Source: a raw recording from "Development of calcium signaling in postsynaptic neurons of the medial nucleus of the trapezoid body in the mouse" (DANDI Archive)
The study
The MNTB is a relay of glycinergic neurons in the auditory brainstem, each driven by a giant glutamatergic synapse, the calyx of Held. The authors image calcium in brainstem slices from mice aged one day to three weeks, spanning hearing onset (about day 12), while giving receptor agonists or trains of electrical stimuli.

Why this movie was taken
It is one of many recordings made to compare receptor-driven calcium signals across ages. Here the slice is from a postnatal day 8 mouse (sex not recorded); NMDA, an NMDA-receptor agonist, is applied in a run that also tests the blocker AP5. Times, order and doses are not stored. Widefield GCaMP fluorescence brightens as calcium rises. Left: fluorescence, uncorrected for bleaching. Right: dF/F against each pixel's first 40 s, with a rough linear bleaching correction and smoothing (black -7.5%, dark grey no change, white +22.4%). Paired light and dark edges there suggest tissue movement; slow darkening may be bleaching; bands or uniform shifts may be optical. Motion is not corrected. The clip runs 0 to 29.91 min in 200 frames, about 9 s apart (one in 3 raw frames, pixels binned 3x3). Scale not recorded; the view may be rotated or mirrored.

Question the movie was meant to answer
Does fluorescence in MNTB cells change during the NMDA and AP5 run, and if so when and in which cells?

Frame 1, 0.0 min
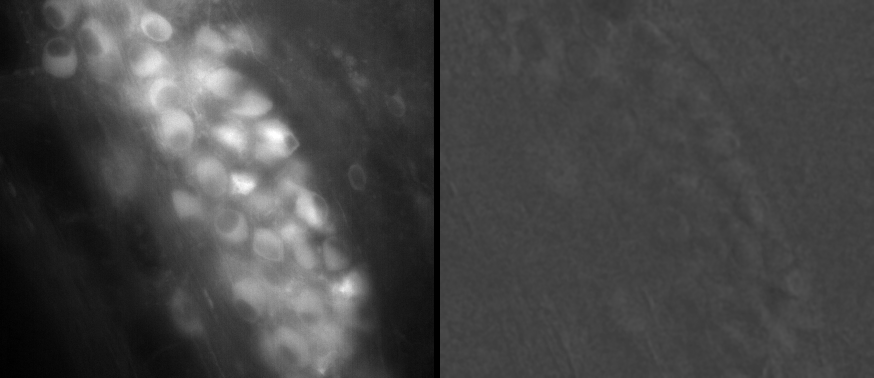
The MNTB principal neurons lie packed in an oblique band through this P8 slice, about four days before hearing onset. Each is a glycinergic relay cell, normally driven by a single calyx of Held that wraps its soma and releases glutamate onto AMPA and NMDA receptors; the calyces themselves cannot be made out here. In other work, these cells carry GluN2A/2B-type NMDA receptors before hearing and switch subunits afterwards, and magnesium blocks them at resting potential (PMC5541344); reports differ on whether their currents shrink with age. They pass calcium once agonist is bound and depolarization relieves that block, and voltage-gated channels and internal stores can add to the rise. Bath NMDA needs no transmitter release, so it tests this receptor pool without the calyx's drive, although calyces of young rats also carry NMDA receptors (PMC5541344). AP5 should suppress any part of the response that depends on NMDA receptors.

For now the neurons appear to be at rest. Dozens of rounded somata carry GCaMP, many with a dim nucleus inside a brighter cytoplasmic ring, as expected when the sensor is largely excluded from the nucleus. A few much brighter, filled cells may express more sensor, or be calcium-loaded from slicing damage; brightness alone cannot separate these. The dF/F map is nearly uniform, with no soma standing out, but this frame belongs to its own 40 s baseline, so it shows a steady start, not absolute calcium.

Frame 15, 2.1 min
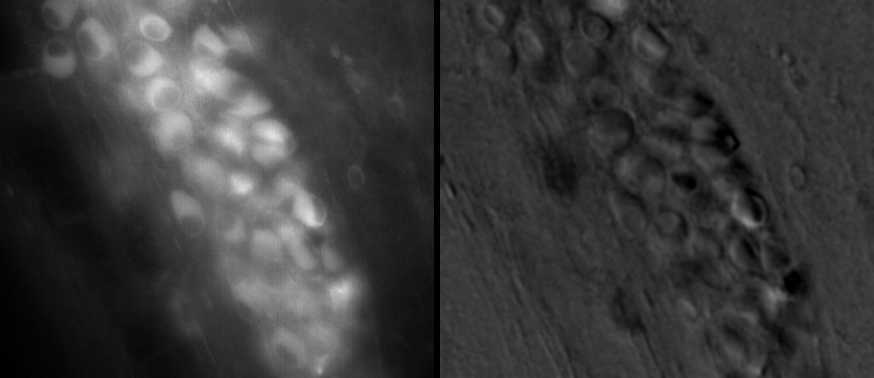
No population-wide calcium response to NMDA is evident in the MNTB neurons yet. Instead, the slice is slowly shifting, probably in depth as well as sideways. From about 0.8 min, paired light and dark rims grow steadily around many somata, while some cells sharpen (a ringed soma in the upper part of the band) and others blur. A shared calcium influx through NMDA receptors should instead brighten whole cell bodies.

The bright, compact soma mid-band and several cells along one flank dim progressively. Loss of focus, perhaps with bleaching, explains this better than simultaneous calcium extrusion, though the movie cannot exclude a fall in calcium.

One soma at the upper edge of the field is the exception: it brightens by 0.8 min, before the rims become strong, and stays raised. It may be a single-cell calcium rise, possibly from spontaneous activity, but its position at the edge leaves movement into view possible.

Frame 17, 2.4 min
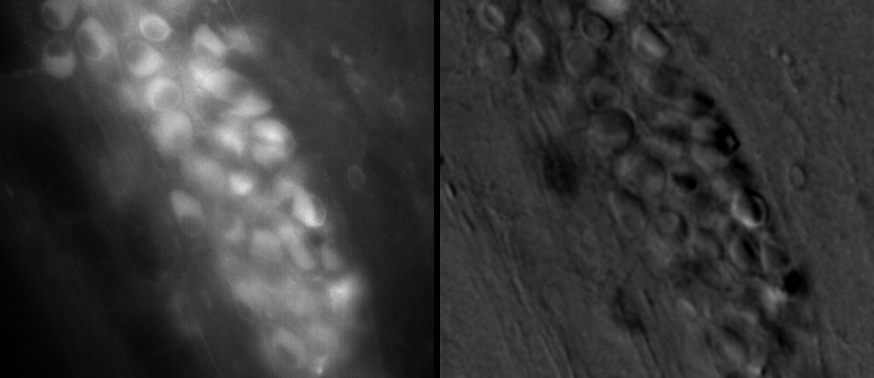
The MNTB neurons show no new calcium response over these roughly 18 seconds. No soma brightens as a whole, and the paired rims and dimmed cells keep nearly the same pattern, so the slice's drift has added little more. The principal neurons appear to be holding near their resting calcium. Either NMDA has not yet reached them, or any receptor current is too small to register, for instance because magnesium still blocks the channels at rest or AP5 is present. The movie cannot tell these apart, since the drug times are unknown.

The soma at the upper edge of the field stays above its baseline, perhaps slightly weaker than before, but that difference is too small to call calcium recovery. Its lasting elevation without a clear rise and fall makes a brief spontaneous transient less likely, leaving a sustained rise or movement into view as the main possibilities.

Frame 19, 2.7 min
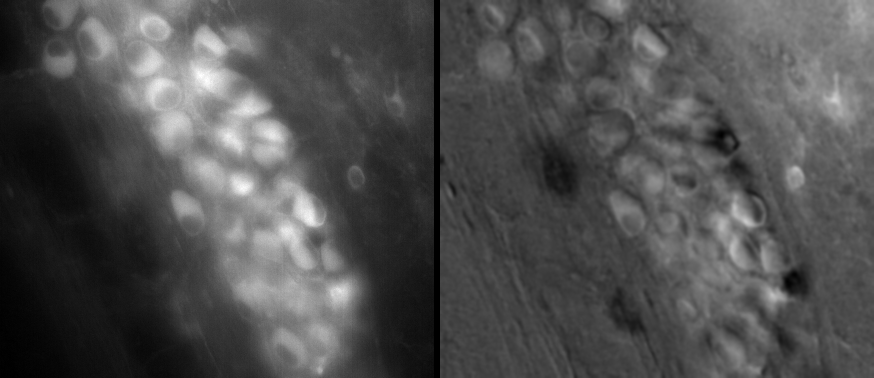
The first population-level calcium rise is starting, in the place and manner expected if NMDA is now reaching the slice. It begins outside the packed band: by 2.6 min a cell with branching processes and a small, isolated rounded cell have brightened, along with the neuropil around them. About 9 s later many MNTB neurons join in. A soma on the opposite flank and one at the band's upper end now brighten across the whole cell body, while the fibre-rich tissue on that far side brightens very little. The slice's slow drift also reverses at this moment, carrying cells back toward their starting places. That shift is only a small fraction of a soma width, so it can thin the older paired rims but cannot fill whole cell bodies.

The likely cause is calcium entry through NMDA receptors, with depolarization relieving magnesium block and recruiting voltage-gated channels. The lead of the outlying cells may reflect agonist arriving from that side, or greater sensitivity; their type is unknown, and they could be neurons or glia. Part of the diffuse neuropil rise may be out-of-focus light. The drift reversal, starting with the calcium rise, could be tissue swelling as ions and water enter, or a change in perfusion. This favours late drug arrival over lasting block for the earlier silence, although the unknown drug times leave the trigger unproven.

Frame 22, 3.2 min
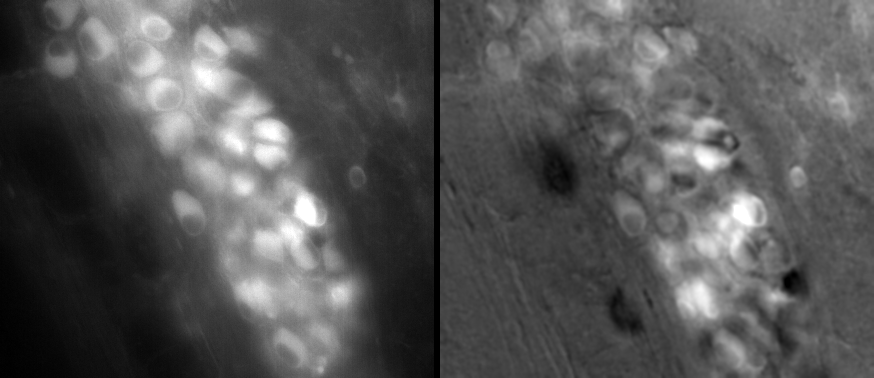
A subset of MNTB neurons now load strongly with calcium, and they are recruited one after another over about 30 s. A soma on the flank facing the outlying cells leads, brightening sharply by 2.9 min. A cluster lower in the band and a neighbouring pair farther up follow by 3.0 min, and most hold or climb through 3.2 min. Whole cytoplasms brighten by roughly 10 to 20%. The tissue is still moving back toward its starting position, but this small return cannot account for whole-cell increases, so calcium entry remains the better explanation.

This sustained rise fits continuing NMDA exposure, probably amplified as each cell depolarizes enough to relieve magnesium block and open voltage-gated channels. The staggered onsets could reflect drug access, receptor number or resting potential.

The branched outlying cell and the soma on the opposite flank have already peaked and slip back slightly, while the small isolated cell nearly holds its level. The branched cell's rise, about 16%, matches that of many band neurons. The outlying cells therefore took part in the same response rather than giving a weak, separate prelude, and their lead fits agonist reaching that side first.

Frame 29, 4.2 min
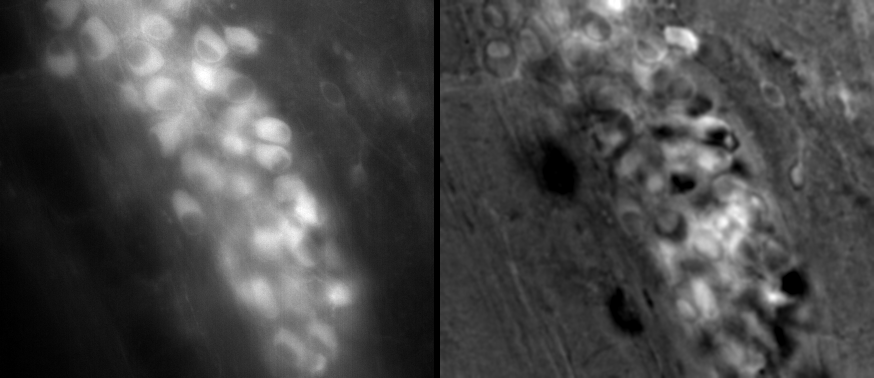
The MNTB response reaches its peak and then begins to end across the whole slice. Around 3.5 min a soma at the band's upper end brightens throughout its body, and the cluster inward of the leading flank soma strengthens. These are the last recruits, consistent with NMDA receptor entry reaching threshold at different times.

From about 3.7 min the signal falls together in early responders, late recruits, outlying cells and the surrounding neuropil. By 4.2 min the field's rise is down to a little over half its peak, and the branched cell, the neighbouring pair and the soma on the opposite flank have lost half or more of theirs. The small isolated outlying cell, which had held its level until then, declines alongside the band neurons. A shared decline points to a common cause such as agonist washout, with calcium extrusion, receptor desensitization or arriving AP5 as other possibilities.

The slice's return movement also stops near 3.6 min, and the earlier drift resumes as the response fades. A previously faint, ring-like cell outside the band comes into view, and the small isolated cell shows a thin process as its body blurs. Dark rims deepen too, so part of the fading in single cells is focal even though the shared fall is not.

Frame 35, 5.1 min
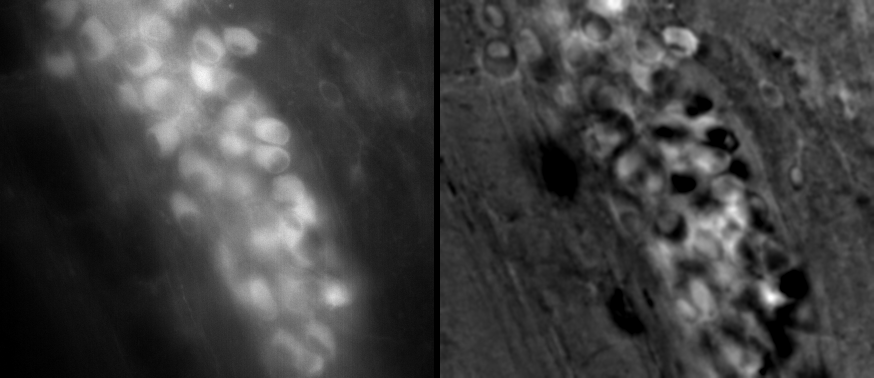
The MNTB neurons have passed their peak and are slowly losing signal, with no new cells recruited. The lower-band cluster inward of the leading flank soma is still well above baseline at 5.1 min, but it fades gradually and its bright area breaks up into separate patches. The late-recruited soma at the band's upper end also weakens slightly yet remains raised. Recruitment took about 30 s, whereas this decline has no sharp step, so nothing here marks a sudden AP5 block.

A slow fall in calcium would fit reduced NMDA-receptor entry, through desensitization or agonist leaving, while pumps and exchangers keep extruding calcium. The persistent elevation suggests that entry continues in some cells or that clearance is slow after a large load.

Dark rims along the flank and beneath several somata deepen in the same period, so continuing drift, defocus or bleaching probably exaggerates the decline. The cluster's remaining signal is therefore better evidence than its exact rate of decay.

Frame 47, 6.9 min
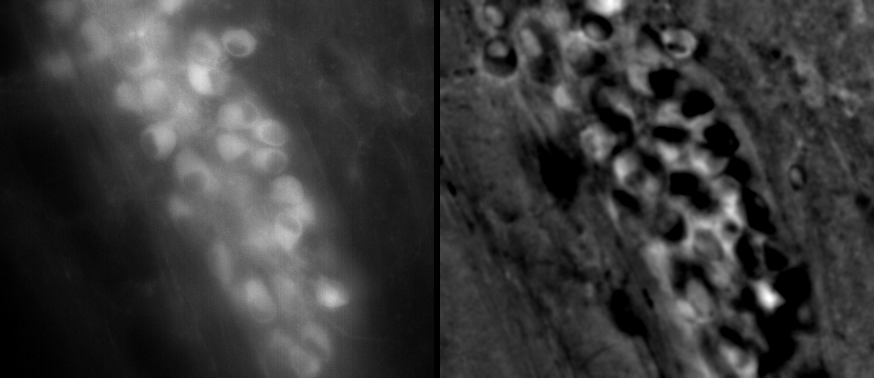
The MNTB neurons continue to wind down without any new recruitment, and slice movement now dominates what can be read from them. The late-recruited soma at the band's upper end, still raised around most of its cytoplasm at 5.1 min, loses much of that signal by 6.9 min. Dark areas spread gradually along the neighbouring flank. Falling calcium could contribute as pumps and exchangers clear the earlier load, but there is no abrupt step to mark AP5 arrival.

The focal plane is probably still shifting: the upper soma and some mid-band cells resolve more clearly as cytoplasmic rings around dim nuclei, while the faint ring-like cell outside the band disappears. The bright lower flank cell pairs a light inner patch with a dark outer one, as expected from inward displacement.

The lower-band cluster persists mainly as a bright mesh between dark hollows. Its remaining signal is therefore weaker evidence for continuing calcium entry than I suggested at 5.1 min.

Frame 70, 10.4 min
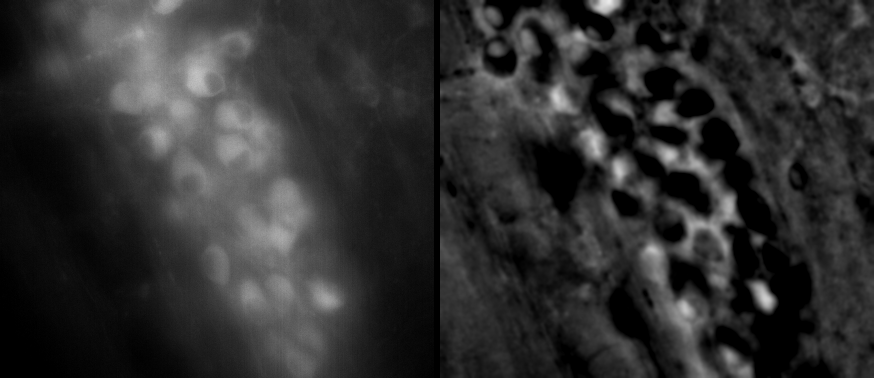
The MNTB neurons show no second calcium response over these 3.5 minutes; they keep losing signal slowly, with no step that would mark a new NMDA or AP5 effect. The late-recruited soma at the band's upper end loses its remaining bright ring by about 8.7 min and then drops partly below its starting level. Calcium clearance alone should bring a cell back toward baseline, so this undershoot points to defocus, bleaching or both, perhaps on top of real recovery by pumps and exchangers.

The slice is probably still moving in depth. An oval cell at the band's lower inner margin gains a clearer outline and brightens gradually, while neighbouring somata blur. Dark, soma-shaped areas enlarge and the mesh between them thins and dims, as expected when cells leave the places they held during the baseline. The oval cell's slow rise is therefore more likely a change of focus than late recruitment.

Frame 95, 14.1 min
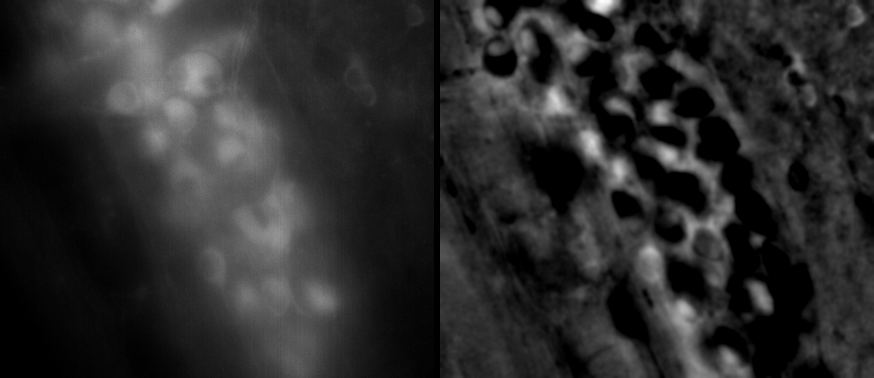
The MNTB neurons stay quiet, with no new calcium rise and no cell recruited over these 3.7 minutes. Either no further agonist reached them, or NMDA-receptor entry was blocked, desensitized or balanced by extrusion. Without a fresh response to suppress, AP5's effect cannot be judged here.

What does change is gradual and looks focal. A soma on the band's inner flank, toward its upper end, resolves into a thin ring around a dim interior, while many lower-band somata soften. From about 11 min, small ringed cells outside the opposite flank also become clearer, and another appears near the field's corner by about 12 min. These cells gain outlines rather than filling with signal, so slow movement into focus explains them better than calcium entry; their type is unknown.

The oval cell at the lower inner margin stops brightening and holds or slightly fades. That plateau neither supports late recruitment nor suggests continued calcium loading. The bright lower flank cell also dims slightly, probably through focus or bleaching.

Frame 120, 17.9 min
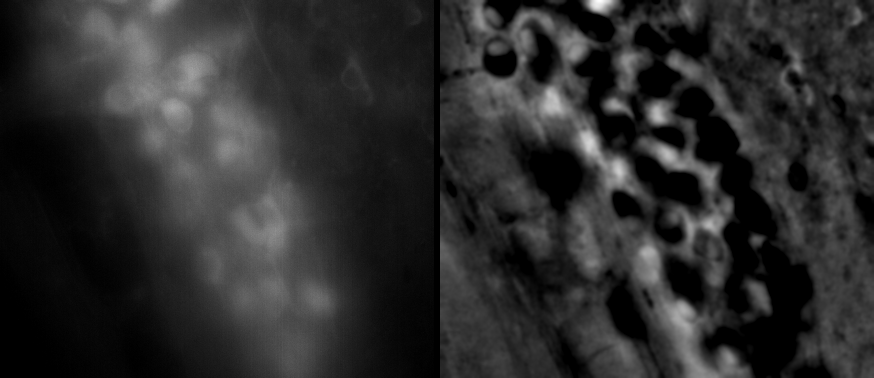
The MNTB neurons remain without a new calcium response over these 3.8 minutes: no soma brightens as a whole, none is newly recruited, and no step marks a drug effect. The relative pattern of raised and lowered areas barely changes, so any calcium left from the earlier rise is either cleared or hidden beneath the accumulated focal shift. This quiet would fit AP5 block, but also absent agonist or desensitized receptors.

The slice is probably still sinking or rising slowly through focus. The ringed soma on the upper inner flank and the oval cell at the lower inner margin lose their outlines, while a neighbouring upper soma becomes crisper. Outside the opposite flank, one small cell keeps a sharp tapered outline as others near it fade. The oval cell's loss of outline, with only slight dimming, supports the earlier reading that its slow brightening was focal rather than calcium loading.

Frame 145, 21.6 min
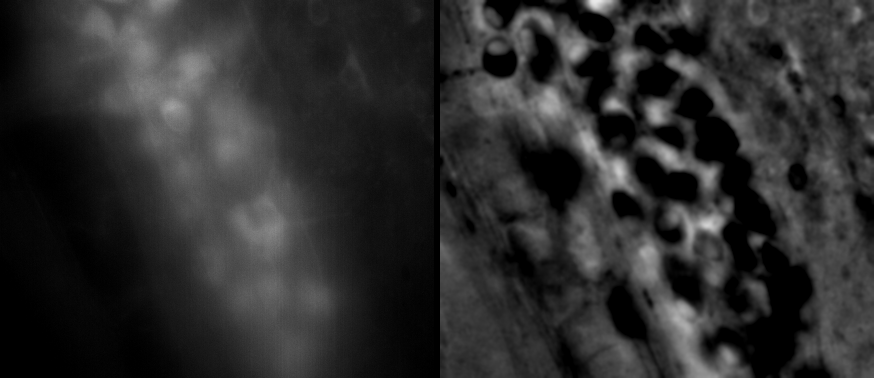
The MNTB neurons and the tissue beside them give a second, much smaller calcium response. From about 18.9 min the steady fading stops and reverses: somata and out-of-focus tissue in the lower band, and the neuropil and small ringed cells outside the opposite flank, brighten together. They peak between about 19.5 and 20.5 min. The lower band rises about 2% above its projected decline, against roughly 9% for the band near 3 min, and the ringed cell near the field's corner rises about 3.5%. The fibre-rich tissue on the band's inner side does not rise, so a field-wide change in illumination explains this poorly. More than half of the rise remains in the lower band at 21.6 min.

A renewed NMDA application is the likely trigger: the same tissue takes part as before, and another recording from this animal rises at the same point in its run. The drift again halts while the response builds, as it reversed in the first one. The small size could reflect residual AP5, desensitized or run-down receptors, or simply that most responsive somata are now blurred and bleached, so it does not measure AP5's block.

Slow movement in depth continues around it. The upper soma that was crisp at 17.9 min softens, and the small tapered cell loses its rounded outline until mainly a thin streak remains. A faint ring-like cell becomes clear near the field's upper edge by about 20.4 min, through focus and probably some calcium.

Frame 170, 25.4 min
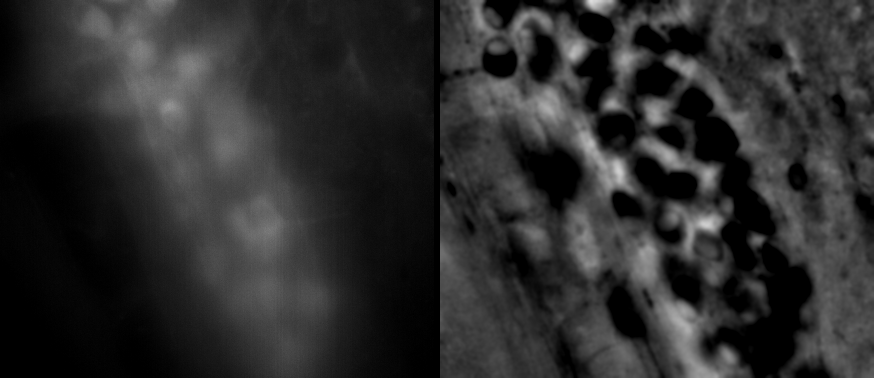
The MNTB neurons return to quiet as the second calcium response ebbs. The extra signal in the lower band and in the tissue outside the opposite flank declines smoothly from 21.6 min and merges with the general fading by about 24.5 min. That fall takes several minutes, slower than the shared decline near 4 min. Gradual loss of agonist with continuing calcium extrusion would fit, and there is no sharp step that would mark AP5 cutting off entry. No soma fills with signal and none is newly recruited. The oval raised patch on the band's inner side and the mesh between the dark hollows keep their layout.

The cells keep losing definition slowly: lower-band somata merge further into haze, the bright mid-band soma softens, and the ring-like cell that had emerged near the field's upper edge fades again. Its fading probably combines falling calcium with slow movement out of focus. The sparsely labelled tissue beside the band lightens slightly and diffusely in dF/F. That probably reflects a linear correction overcompensating as bleaching slows, rather than calcium rising in neuropil.

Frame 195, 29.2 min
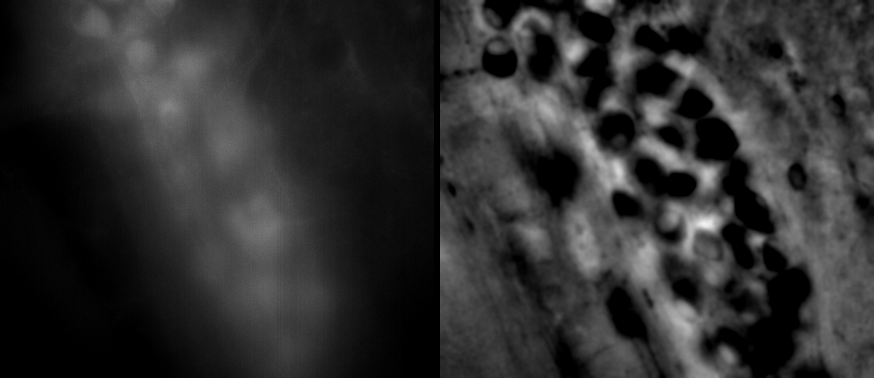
The MNTB neurons show no new calcium response from 25.4 to 29.2 min. No soma fills with signal, and no recruitment spreads between neighbours. The mesh between the dark hollows and a small rounded patch in the lower band lighten slightly and gradually in dF/F, while the hollows shrink at their edges. The fluorescence itself does not brighten, and the somata soften further. This shared creep therefore probably reflects bleaching overcorrection plus residual focal drift, rather than renewed NMDA-receptor entry.

Across the run so far there are two calcium rises: the strong, staggered recruitment of a subset of neurons, mainly from 2.6 to 3.5 min and led by tissue outside the band, and a weak, diffuse one that peaked near 20 min. NMDA is the likely trigger of both, but the unknown drug times leave that unproven. The long silence between them fits AP5 block, absent agonist or desensitized receptors equally well, so the movie does not establish AP5's effect.

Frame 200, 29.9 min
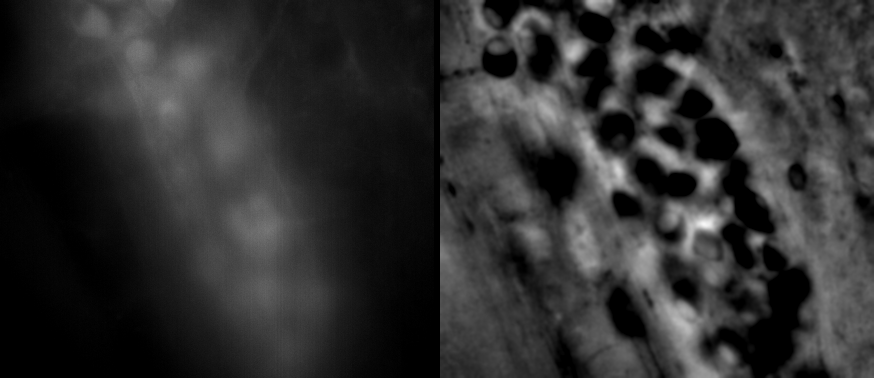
The MNTB neurons do not visibly change over these last 40 or so seconds. No soma fills with signal, none is recruited, and the oval patch on the band's inner side, the mesh and the dark hollows all keep their outlines and levels from frame to frame. The slow lightening noted at 29.2 min is too gradual to register over so short a span.

This stillness is informative mainly by contrast. The recruitment near 3 min developed within a comparable time, so a similar response in cells still resolved would probably have shown here. The recording therefore ends with no sign of renewed NMDA-receptor entry, nor of a rebound that might follow AP5 washout. Weak calcium changes could still be hidden, because many neurons are now blurred and dimmer than at the start, and their resting calcium cannot be judged.

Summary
MNTB principal neurons are glycinergic relay cells, each normally driven by a calyx of Held. Bath NMDA needs no release from the calyx: bound receptors pass calcium once depolarization relieves magnesium block, voltage-gated channels can amplify the rise, and pumps and exchangers then clear it.

At 0 min the P8 neurons appeared at rest. Until about 2.4 min the main change was slice drift, apart from one ambiguous soma at the field's edge. At 2.6 to 2.7 min a branched cell, a small isolated cell and neuropil outside the band brightened, followed by many neurons. A subset then loaded strongly and in sequence, with a flank soma leading by 2.9 min, other cells following by 3.2 min and late recruits near 3.5 min. From about 3.7 min cells and neuropil declined together, losing about half the rise by 4.2 to 4.5 min, with a slower tail. A second, weaker rise began near 18.9 min in the lower band and in the tissue outside the flank, peaked near 20 min and faded by about 24.5 min. By 6.9 min movement dominated dF/F, and by 21.6 min most somata were blurred and dim, so their final calcium level is unknown.

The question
Yes for NMDA, no for AP5. Fluorescence rises twice. The first response, from 2.6 min, peaks near 3.5 min at roughly 10 to 25% in responding somata: at 3.2 min a flank soma, a neighbouring pair and a lower-band cluster are clearly raised, with whole cell bodies brightening. Outlying cells rise first. The second, near 20 min, is only about 2% across the lower band and the outlying tissue, with up to about 3.5% in a small ringed cell near the field's corner. Another recording from the same animal rises at both of these run times, first strongly and then weakly, which makes two scheduled NMDA applications likely. Drug times are missing.

The movie does not show what AP5 does. The silence between the responses fits block, absent agonist or desensitization. The smaller second rise could be partial AP5 block, incomplete recovery from it, receptor run-down, or blurred and bleached cells. At 6.9, 21.6 and 29.9 min, dark soma-shaped hollows mark places cells left or blurred, so they are not evidence of low calcium. Late amplitudes and the responding fraction are unreliable.

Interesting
1. Neighbouring neurons join over tens of seconds and unequally. This could reflect differences in NMDA-receptor number, resting potential or calyx maturity, or simply drug access. I am fairly sure of the stagger, but not of its cause. Repeat with a dye marking agonist arrival, low magnesium and tetrodotoxin, then patch early and late cells.

2. A branched cell and a small isolated cell outside the band lead the first response. The branched cell fades slightly early, whereas the isolated one holds until the band declines. Agonist arriving from that side is the simplest cause; they could also be more sensitive neurons, or glia. Confidence is moderate for timing and low for identity. Cell-type markers and reversed flow direction would help.

3. The tissue's steady drift reverses as the first calcium rise begins, resumes as it fades, and pauses again during the second. The shift is uneven across the slice and largest on the side that responds first. NMDA makes cultured cortical neurons swell (PMC3758302), so swelling is plausible, but a flow or solution change at drug delivery could do the same. Confidence is good for the timing and low for the cause. Compare z-stacks with a calcium-insensitive marker, with and without NMDA and AP5, and with a vehicle switch.

